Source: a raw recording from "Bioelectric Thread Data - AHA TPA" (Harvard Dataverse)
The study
Fibrin threads are seeded with human iPSC-derived cardiomyocytes (WTC-GCaMP6f line) and 5% cardiac fibroblasts, and are meant to carry excitation between pieces of heart tissue. The collection maps threads made under different fabrication and culture conditions.

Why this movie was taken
It is one of several repeated trials on one thread, unpaced or paced at 0.5-2 Hz, so trials are not independent. Culture was RPMI/B27 (inferred from file names). Here the trigger channel records 14 electrical pulses, first at 0.55 s, then every 0.570 s (1.75 Hz); the pacing site is logged as "top right". A stimulus does not imply a response. Four panels show one field (channels inferred from signals). Top: voltage dye di-4-ANEPPS, raw left, -dF/F (0-2%) right; dominated by motion and vibration, not a reliable voltage readout. Bottom: GCaMP6f, raw left, dF/F (0-18.6%) right, brighter when calcium is higher. Change runs black-purple-orange-pale yellow against a running baseline (2 s top, 4 s bottom), lightly smoothed, damped in dim areas. 60 µm per camera pixel, enlarged 2x. 409 frames of 20 ms, each averaged from 1 ms frames, 0-8.18 s. Motion is uncorrected; use of a contraction blocker is not recorded. Edge flicker can be movement, and glow beside tissue scattered light.

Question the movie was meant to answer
Where and when does calcium change along the thread during 1.75 Hz pacing, and how do any changes relate in time to the stimuli?

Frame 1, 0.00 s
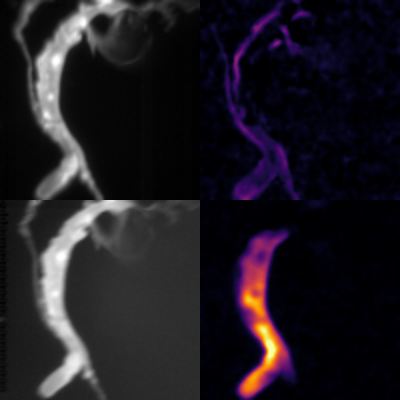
This is an engineered cardiac tissue: human iPSC-derived cardiomyocytes, with a few cardiac fibroblasts, populate a fibrin thread about a millimetre or more wide. It curves down to a blunt lower stump, with thinner strands beside it and at the lower fork. In cardiomyocytes generally, an action potential opens L-type channels, the entering calcium triggers release from the sarcoplasmic reticulum, and SERCA and the sodium-calcium exchanger then clear it. Gap junctions pass excitation between cells, so a well-coupled thread should carry each beat along its length. Pacing at 1.75 Hz tests whether these cells follow every 0.570 s and where each rise begins.

Calcium is already elevated before the first recorded pulse at 0.55 s. GCaMP6f dF/F is strongest in the lower bend, high in the stump, moderate in the upper body, and absent from the thread's uppermost stretch and most of the thin strands, despite raw fluorescence there. The cells are therefore probably mid-transient, either beating spontaneously or answering an earlier pulse; extending the train backward would put one at about -0.02 s. One frame cannot separate rise from decay, or show direction. The uneven signal may reflect timing, cell density or baseline. The voltage panel's edge-hugging signal looks like movement.

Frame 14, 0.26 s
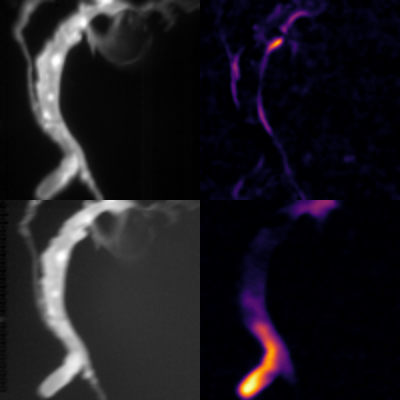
The thread is recovering from one calcium transient in sequence from top to bottom, while another begins at its upper end. GCaMP6f signal in the upper body falls steadily to near baseline and the middle follows, yet the stump brightens until about 0.18 s and stays high. The lower cells therefore appear to be in a later phase of the same beat, most simply because excitation reached them last, although slower calcium removal there could add to the lag.

From about 0.12 s, calcium rises in the tissue along the top edge, on the side logged for pacing, then spreads toward the still-recovering body. That stretch was thus dark at 0.00 s at least partly because of timing, not unresponsive cells. No pulse has yet been recorded, so this may be spontaneous firing upstream or a delayed answer to an unrecorded pulse. The voltage panel's signal shifts between the thread's opposite edges, as expected from movement.

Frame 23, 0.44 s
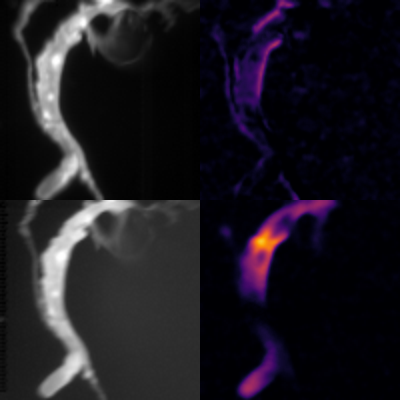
The thread now carries a new beat downward while the previous one dies away at its lower end. Calcium rises in the upper body from about 0.28 s, and its leading edge then travels down to about mid-thread, slightly ahead along the inner curve by 0.44 s. The stump and bend fade together, leaving a gap between the two transients where calcium is lowest. This visible sequence supports late arrival as the main reason for the earlier stump lag.

From 0.32 to 0.44 s the front covers 2-3 mm, about 2-2.5 cm/s if the view spans the logged 12 mm, or half that if 60 µm is one pixel before enlargement. Either is slow: 3-week human stem-cell-derived cardiac patches conduct at about 25 cm/s (PMC5705709). Sparse gap-junction coupling, thin or patchy muscle, or incomplete recovery of sodium channels could explain this. Crossing the thread at this pace takes slightly longer than 0.570 s, so two beats can coexist.

This beat precedes the first recorded pulse. In the voltage panel, a faint interior signal rises about 0.05-0.08 s before calcium at the shoulder, upper body and mid-thread. Depolarization should lead calcium in this way, but tissue movement could also contribute.

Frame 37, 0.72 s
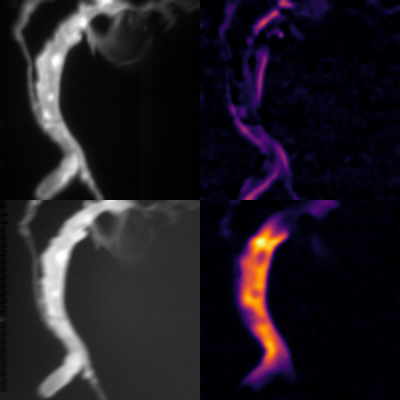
The thread completes delivery of the earlier beat to its lower end while its upper end begins another. The GCaMP6f front passes the bend by about 0.62 s and enters the stump by 0.72 s, still at roughly 2-2.5 cm/s. The fork therefore causes no obvious delay, and the stump cells had nearly recovered before being excited again. Behind the front, the upper body stays high while the top end recovers first, so each region runs through the same cycle later than the one above it.

The 0.55 s pulse neither interrupts this wave nor raises calcium throughout the thread. Instead, new calcium appears at the top edge at about 0.68 s, roughly 0.13 s later. The earlier rise, near 0.12 s, would have a similar delay from an unrecorded pulse at -0.02 s, favouring pacing. Spontaneous firing is an unlikely source: in two unpaced trials of this thread, only one beat appeared in about 8 s, and it started in the lower part of the body and spread both ways.

In the voltage panel, the faint interior signal runs slightly ahead of calcium at 0.54 s, as depolarization should; the later edge bands look like movement.

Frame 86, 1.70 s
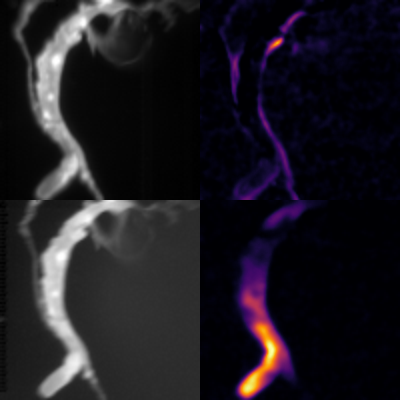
The thread's upper end keeps to the pacing interval, but the muscle below is falling behind. A second full wave descends: calcium rises at the shoulder, where the top strip joins the body, at about 1.02 s, reaches mid-thread by 1.20 s, the bend by 1.38 s and fills the stump by 1.70 s. It crosses mid-thread about 0.7 s after its predecessor, although the body still conducts near 2 cm/s.

Most of the lost time lies above the body. Top-edge-to-shoulder lag was about 0.20 s for the first wave and 0.34 s for the second, with both the upper strip and its approach to the shoulder slowing; the run from shoulder to stump lengthened only from 0.40 to 0.46 s. The top strip rises again by 1.24 s after the 1.12 s pulse, but this front stops advancing at about 1.4 s, roughly a millimetre short of the shoulder. By 1.70 s the strip is fading and the shoulder's calcium is low and still falling, so the beat has probably failed. Lengthening delay before a missed beat would be Wenckebach-like block, probably from weak coupling, incomplete recovery or a narrow strip driving a wider body. The 1.69 s pulse is too recent to judge.

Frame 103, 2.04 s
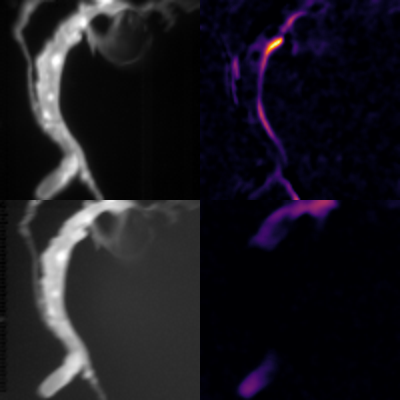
The thread drops one beat at the shoulder, then conducts the next. The beat that followed the 1.12 s pulse fades from the top strip by about 1.82 s without any calcium rise in the body, so it was blocked rather than late. The earlier lengthening of top-to-shoulder delay, followed by this missed beat, fits Wenckebach-like block.

The next rise appears at the top edge at about 1.82 s, 0.13 s after the 1.69 s pulse. It follows the strip by 1.98 s and by 2.04 s is exciting the shoulder, beyond where its predecessor stopped, at about 2-3 cm/s. The skipped beat probably gave the cells around the shoulder extra time to regain excitability, for example through sodium-channel recovery. That argues for rate-dependent block, not a permanent break, and in a trial of this thread at 1.6 Hz every beat passes. Weak coupling or a narrow strip driving a wider body could still lower the safety margin.

Meanwhile the body clears calcium from top to bottom, leaving the lower end as the last part above baseline. The voltage panel's edge bands still look like movement.

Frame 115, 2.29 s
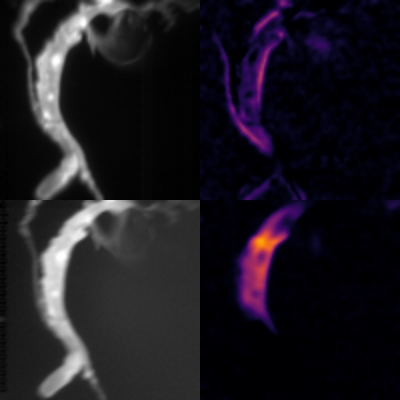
The beat that followed the dropped one is now conducting normally through the body. Its GCaMP6f front advances steadily to near the lower bend, covering about 6 mm in 0.25 s, or roughly 2.4 cm/s, without stalling past the shoulder. It reaches mid-thread around 2.17-2.21 s, about 0.5 s after the 1.69 s pulse, compared with about 0.65 s from the 0.55 s pulse for the preceding wave. This shortened delay after a missed beat strengthens the Wenckebach-like interpretation: the shoulder probably used the pause to recover excitability.

Calcium peaks just below the shoulder while the top strip returns toward baseline, and the stump finishes recovering by about 2.17 s, leaving relaxed muscle ahead of the front. Small dark spots in the active body match bright raw spots, so high baseline fluorescence may mask calcium changes there. The voltage panel's faint interior signal extends slightly beyond the calcium front, compatible with depolarization, though movement could produce it. The 2.26 s pulse is too recent to judge.

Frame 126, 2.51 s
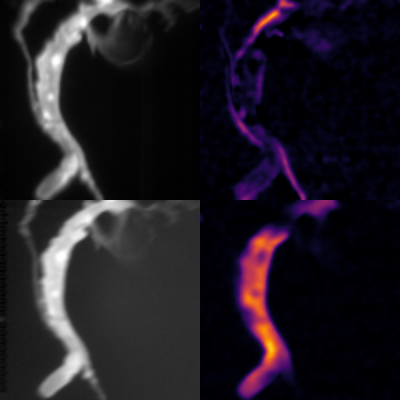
The recovered beat completes delivery to the thread's lower end while the next paced beat starts at the top. The GCaMP6f front passes the bend, reaches the fork near 2.38 s and enters the stump at 2.44 s, at roughly 2-2.5 cm/s, with no visible stall. The approach to the shoulder therefore remains the weak point; the lower muscle conducts whatever gets past it.

Calcium at the top edge rises again at about 2.38 s, 0.12 s after the 2.26 s pulse. This repeated delay strengthens the case that pacing drives the strip. The strip below it looks dark at 2.51 s only against the running baseline: in raw fluorescence its calcium is still more than half of its beat-to-beat range, and just below the shoulder it has barely begun to fall, nearly 0.5 s after arrival. The new beat is therefore entering incompletely recovered tissue. If excitability there recovers comparably slowly, the beat may be delayed, but its passage is not yet visible.

Voltage signal inside the stump slightly precedes calcium, as depolarization should, though movement remains possible.

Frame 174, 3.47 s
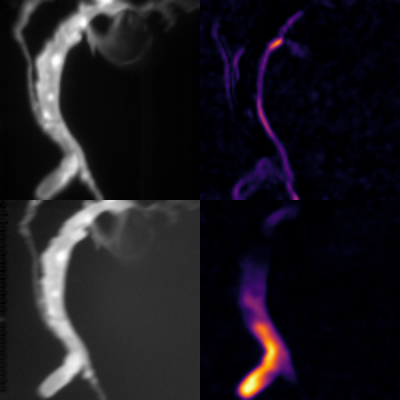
The shoulder passes one more beat late, then appears to drop the next, repeating the earlier cycle. The beat from the 2.26 s pulse fills the strip by 2.67 s, while the shoulder has cleared only about half of its previous calcium. GCaMP6f rises again at the shoulder at about 2.74 s, and the front passes mid-thread at 2.92 s, about 0.66 s after the pulse versus 0.5 s for the preceding beat. It then runs through the bend near 2 cm/s and enters the stump at 3.20 s. Most of the extra delay arose in the lower strip on the way to the shoulder, which took 0.24 s instead of 0.12 s.

The strip answers the 2.83 s pulse too, with top-edge calcium up by 2.96 s. Its front stops at about 3.2 s, roughly half a millimetre further along than the earlier blocked beat but still short of the shoulder, and by 3.47 s the strip is fading above a dark shoulder. If that beat has failed, the recorded pattern is two conducted beats per three pulses, with lengthening delay: 3:2 Wenckebach-like block, probably because cells near the shoulder have too little recovery time at 1.75 Hz. The body below is still conducting what it receives. The 3.40 s pulse is too recent to judge.

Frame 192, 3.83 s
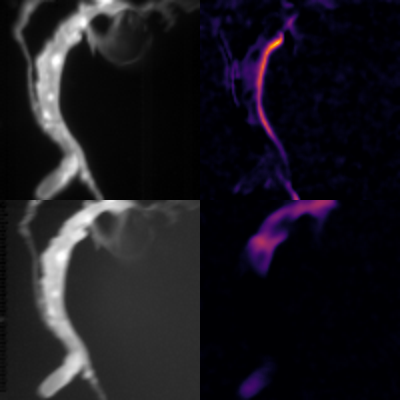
The thread confirms the dropped beat and starts the cycle again. The beat from the 2.83 s pulse is nearly gone from the strip by 3.53 s without exciting the shoulder, so it was blocked rather than late. New GCaMP6f signal appears at the top edge at about 3.52 s, 0.12 s after the 3.40 s pulse. This beat crosses the shoulder by 3.77 s and enters the body at about 2.4 cm/s.

The pulse-to-shoulder delay, about 0.36 s, matches that of the earlier post-pause beat from the 1.69 s pulse, three pulses before. That repeat supports regular 3:2 Wenckebach-like block over chance failure: each pause probably lets the cells around the shoulder regain excitability.

The body meanwhile clears calcium from top to bottom, and by 3.83 s only the lower end remains slightly raised. The advancing beat therefore meets muscle whose calcium is already near baseline. The voltage panel's strong inner-edge band is best read as movement.

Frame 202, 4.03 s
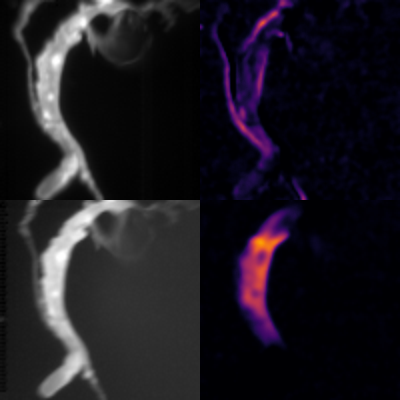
The thread is carrying the post-pause beat down a fully recovered body, repeating what it did one three-pulse cycle earlier. The GCaMP6f front advances without stalling to the lower bend, about 5 mm in 0.20 s, or roughly 2.5 cm/s. It passes mid-thread near 3.9 s, about 0.5 s after the 3.40 s pulse, matching the delay after the 1.69 s pulse. This agreement supports a repeating 3:2 pattern in which the pause restores conduction through the shoulder.

The stump reaches baseline by about 3.93 s, before the front arrives. Calcium stays highest just below the shoulder while the top strip clears from its upper end, so upstream cells are ready earlier than the shoulder they must excite next. The 3.97 s pulse has raised no calcium yet, as expected from the usual delay of 0.13 s or more.

The voltage panel's faint signal in the still calcium-quiet stump could be early depolarization, but the bright band's switch from inner to outer edge shows that movement contributes.

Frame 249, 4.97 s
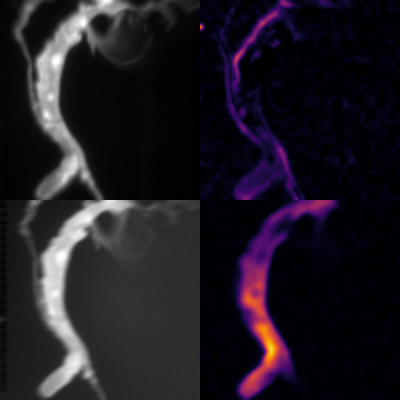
The thread is repeating the second step of its 3:2 cycle: the beat after the recovered one gets through the shoulder, but late. The recovered beat from the 3.40 s pulse fills the bend and stump by 4.35 s. The 3.97 s pulse is followed by GCaMP6f signal at the top edge by 4.10 s and along the strip by 4.26 s, yet the shoulder rises only at 4.44 s, while calcium there is still about half raised. The front passes mid-thread at 4.62 s, 0.65 s after the pulse, like its counterpart from the 2.26 s pulse. It then runs at about 2-2.5 cm/s into the stump, so the extra delay again belongs mainly to the approach to the shoulder, probably because cells there are only partly re-excitable.

This late beat lifts body calcium to nearly the same peak as its predecessor, but by a rise about half as large, because it starts before the previous transient has cleared. Less complete recovery of calcium release could add to this, though the movie cannot separate the two.

The 4.54 s pulse is followed by calcium at the top edge by 4.67 s and along the strip by 4.8 s. By 4.97 s this front has come close to the shoulder, where calcium shows no upturn and is still falling. The 3:2 pattern predicts failure, which now looks likely.

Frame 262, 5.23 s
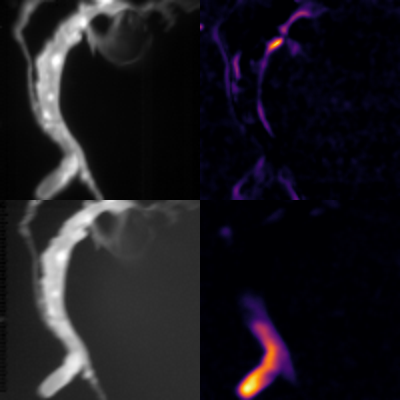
The thread drops its third beat at the shoulder, as the 3:2 pattern predicted. The strip's calcium from the 4.54 s pulse fades from the top edge downward, while GCaMP6f at the shoulder only falls, with no second rise; in raw fluorescence the shoulder is still about a quarter raised at 5.09 s and a tenth at 5.23 s, later than the running baseline suggests. The blocked beats now follow the 1.12, 2.83 and 4.54 s pulses, exactly three pulses apart, which makes chance failure unlikely. The beat probably reached cells near the shoulder that were still too refractory to fire, and the strip's brief excitation had passed before they recovered.

The failures are not identical. The three blocked fronts died roughly 1.2, 0.6 and 0.4 mm short of the shoulder, each penetrating further than the last, so tissue near the shoulder is probably gaining excitability during pacing.

Below the block, the muscle finishes the preceding late beat. The body recovers from the top down, and the stump brightens until about 5.15 s and stays highest, as the last region activated. The faint signal at the top edge 0.12 s after the 5.11 s pulse is the start of the next beat, matching the usual delay. If the cycle holds, it should cross the shoulder near 5.5 s.

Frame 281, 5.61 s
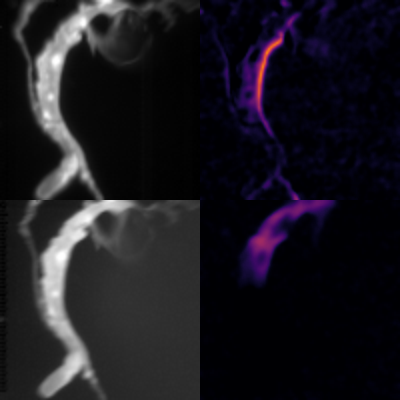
The thread begins its next three-pulse cycle on schedule: the beat after the blocked one passes the shoulder without stalling, as predicted. After the 5.11 s pulse, GCaMP6f rises clearly at the top edge by 5.29 s, reaches the shoulder by 5.49 s and nears mid-thread by 5.61 s, close to the 0.5 s delay of the beats after the 1.69 and 3.40 s pulses. The front advances about 3 mm between 5.49 and 5.61 s, near 2.5 cm/s. This third repeat strengthens the interpretation that the pause restores shoulder excitability, although calcium alone cannot show whether sodium-channel recovery is the mechanism.

The lower muscle meanwhile finishes clearing the late beat, with the stump almost at baseline by 5.55 s, so the new wave again has recovered tissue ahead. Faint signal inside the body in the voltage panel extends beyond the calcium front, as early depolarization could, but the strong inner-edge band looks like movement.

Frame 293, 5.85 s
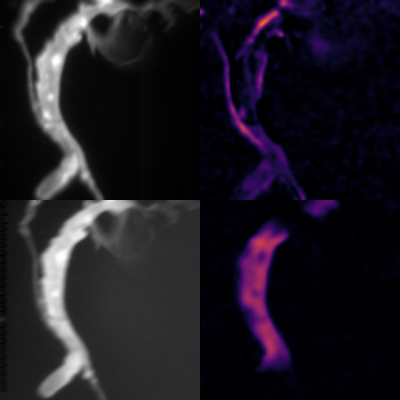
The thread delivers the recovered beat to its fork while the strip starts the second beat of the cycle. The GCaMP6f front covers about 6 mm in 0.24 s, near 2.5 cm/s, and begins entering the stump at 5.85 s, about 0.74 s after the 5.11 s pulse. The post-pause beat from the 1.69 s pulse needed about 0.72 s, so the whole route, not just the shoulder, repeats closely. At 5.73 s the front leads along the inner curve, perhaps because that path is shorter.

The strip clears from its upper end, then the top edge rises again by 5.81 s, 0.13 s after the 5.68 s pulse. Calcium just below the shoulder is still high, so this beat faces incompletely recovered tissue; if the cycle holds, it should cross late, near 6.2 s.

In the voltage panel, interior signal enters the stump ahead of calcium, as depolarization would, but the outer-edge band still looks like movement.

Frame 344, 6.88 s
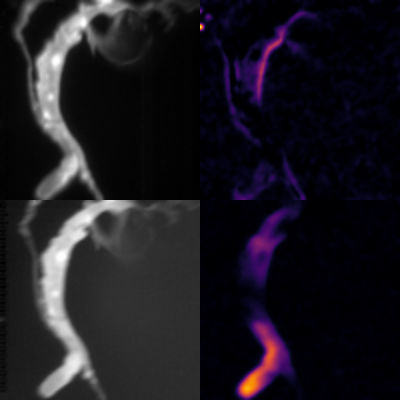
The shoulder breaks the strict 3:2 pattern by passing a third consecutive beat. The second beat behaves as forecast: after the 5.68 s pulse, GCaMP6f rises at the shoulder at 6.14 s, passes mid-thread at 6.32 s and enters the stump at 6.60 s, travelling near 2 cm/s.

The beat from the 6.25 s pulse held the place in the cycle that failed three times before. It reaches the shoulder at about 6.70 s and is well into the upper body by 6.88 s, while the second beat is still high in the stump, so this is a new transient. The gap between the two is not full recovery: in raw fluorescence the shoulder's calcium had fallen only to about half of its range before rising again, and the running baseline makes it look darker and the body's signals weaker than they are.

Pulse-to-shoulder delays are roughly 0.35, 0.46 and 0.45 s, so the third beat arrives no later than the second. Its lag appears further on: the first 2-3 mm below the shoulder take about 0.18 s, against 0.14 and 0.10 s for the two beats before. Because each blocked front had died nearer the shoulder than the last, this passage looks like the end of a gradual gain in excitability, perhaps through shortening refractoriness. The 6.82 s pulse is too recent to judge.

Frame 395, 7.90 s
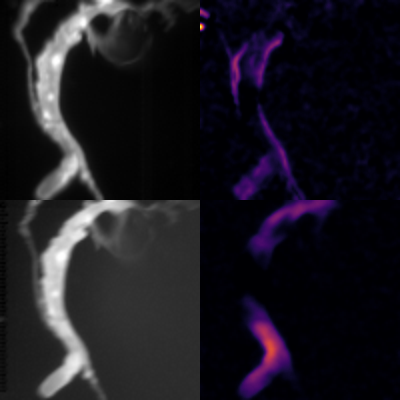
The thread has moved from intermittent block to one-to-one conduction: every paced beat since the 5.11 s pulse has now crossed the shoulder. The third beat enters the stump at about 7.28 s. By then the next one, from the 6.82 s pulse, is at the shoulder; it enters the stump at 7.88 s, while GCaMP6f from the 7.39 s pulse rises at the shoulder at 7.80 s.

The bottleneck has shifted downstream. Pulse-to-shoulder delay settles at about 0.40 s, shorter than for the late beats of the 3:2 cycle, but the run from shoulder to stump lengthens from 0.40 s in the post-pause beat to 0.46, 0.58 and 0.66 s, a fall from about 2.3 to 1.4 cm/s. Without pauses, the body muscle now also receives each beat before it has recovered, which probably slows conduction there through partly available sodium channels.

Calcium no longer returns to rest between beats. At the shoulder and through the body it falls only to about half of its range before the next rise, so the darkening before each beat, as at 7.22 and 7.74 s, comes from the running baseline. Peak calcium is only about a tenth lower than after a pause; the rise is smaller mainly because it starts higher. Shorter action potentials at a sustained rate could explain the steady passage, but calcium cannot show this directly.

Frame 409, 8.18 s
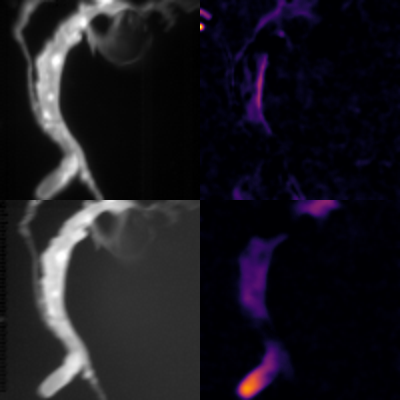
The thread keeps passing beats one-to-one through the shoulder, and the newest one descends about as slowly as the two before it. The front from the 7.39 s pulse reaches mid-thread at about 8.02 s, 0.63 s after its pulse, slightly sooner than the 0.68-0.69 s of its two predecessors. It covers nearly 3 mm of the body between 7.90 and 8.08 s, near 1.6 cm/s, against over 2 cm/s in that stretch after a pause. By 8.18 s it has arrived just above the bend, where calcium from the previous beat is still about half raised and falling. Cells there are probably only partly re-excitable. Its faint GCaMP6f signal is largely a product of the raised running baseline: raw calcium in the upper body peaks almost as high as before. Delivery of this beat to the stump is not seen.

The stump is still near its peak from the 6.82 s pulse. At the top edge, calcium rises by 8.08 s after the last pulse, at 7.96 s, with the usual delay of 0.12-0.13 s.

The strip thus responded to all 14 pulses. Of the 13 with known fates at the shoulder, 10 crossed and three were blocked, so recovery between beats, more than stimulus capture, seems to limit this thread at 1.75 Hz.

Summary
In this fibrin thread, cardiomyocytes appear to relay excitation from cell to cell, and GCaMP6f reports the calcium rise that follows. Each wave starts at the top edge, crosses a strip and the shoulder where it joins the body, then descends through the bend to the stump. After a pause it travels at about 2.3 cm/s if the view spans the logged 12 mm (half that if 60 µm is one pixel before enlargement). Crossing takes so long that two beats often coexist, and each region clears in the order it was activated. One wave was already descending before the first recorded pulse, probably from earlier pacing.

From 0.55 to about 5.2 s, the thread passed two beats of every three, the second later than the first. Beats from the 1.12, 2.83 and 4.54 s pulses died just above the shoulder, a 3:2 Wenckebach-like pattern. From the 5.11 s pulse onward, five consecutive beats crossed. The shoulder delay settled near 0.40 s, but the body then conducted more slowly, down to about 1.4 cm/s, and calcium no longer fell to rest between beats.

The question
The movie answers this clearly for the route and timing of calcium, and partly for cause. All 14 pulses were followed by calcium at the top edge after 0.12-0.13 s. Post-pause beats reached the shoulder about 0.35 s, mid-thread 0.5 s and the stump 0.75 s after the pulse; second beats took 0.47, 0.65 and 0.93 s. Ten beats crossed the shoulder, three were blocked, and the last is unresolved. The 1.70 s frame shows the strip active above a dark shoulder; 3.83 and 5.61 s show recovered beats crossing; 6.88 s shows the first third-in-a-row beat entering the body. Spontaneous firing is an unlikely driver: two unpaced trials of this thread each show one beat in about 8 s, starting low in the body. The mechanism of block and true activation times remain uncertain without reliable voltage, although a faint interior voltage signal led calcium by about 0.04-0.1 s.

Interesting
First, block ends without any change in pacing, and it ends gradually. The three blocked fronts died about 1.2, 0.6 and 0.4 mm short of the shoulder, and the next beat in that position crossed. A repeat trial did the same one cycle earlier, with nearly identical delays, while a 1.6 Hz trial passed every beat. I am confident of the switch and that block depends on rate; shortening refractoriness is a guess. Longer trains at several rates, with motion-corrected voltage mapping, would test it.

Second, block always occurs in the last millimetre or so above the shoulder, while the fork causes no obvious delay. In patterned human stem-cell-derived cardiomyocytes, narrow-to-wide transitions promote block at high rates (PMC6610482), but here the thread widens only modestly and the beat fails before the shoulder, so weak coupling or long refractoriness may matter more. Pacing from the stump would test for direction-dependent block, and connexin-43 and cell-density staining would show coupling and muscle continuity.

Third, once every beat passes, the bottleneck moves into the body: shoulder-to-stump time rises from 0.40 to 0.66 s. The late dimming is mostly the running baseline, since raw peaks fall only about a tenth while calcium between beats stays half raised. In the repeat trial, total delay peaked and then eased slightly, so the slowing may be a transition and not a decline. Premature stimuli at graded intervals, analysed with a fixed baseline alongside voltage, could separate slow calcium clearance from lost excitability.

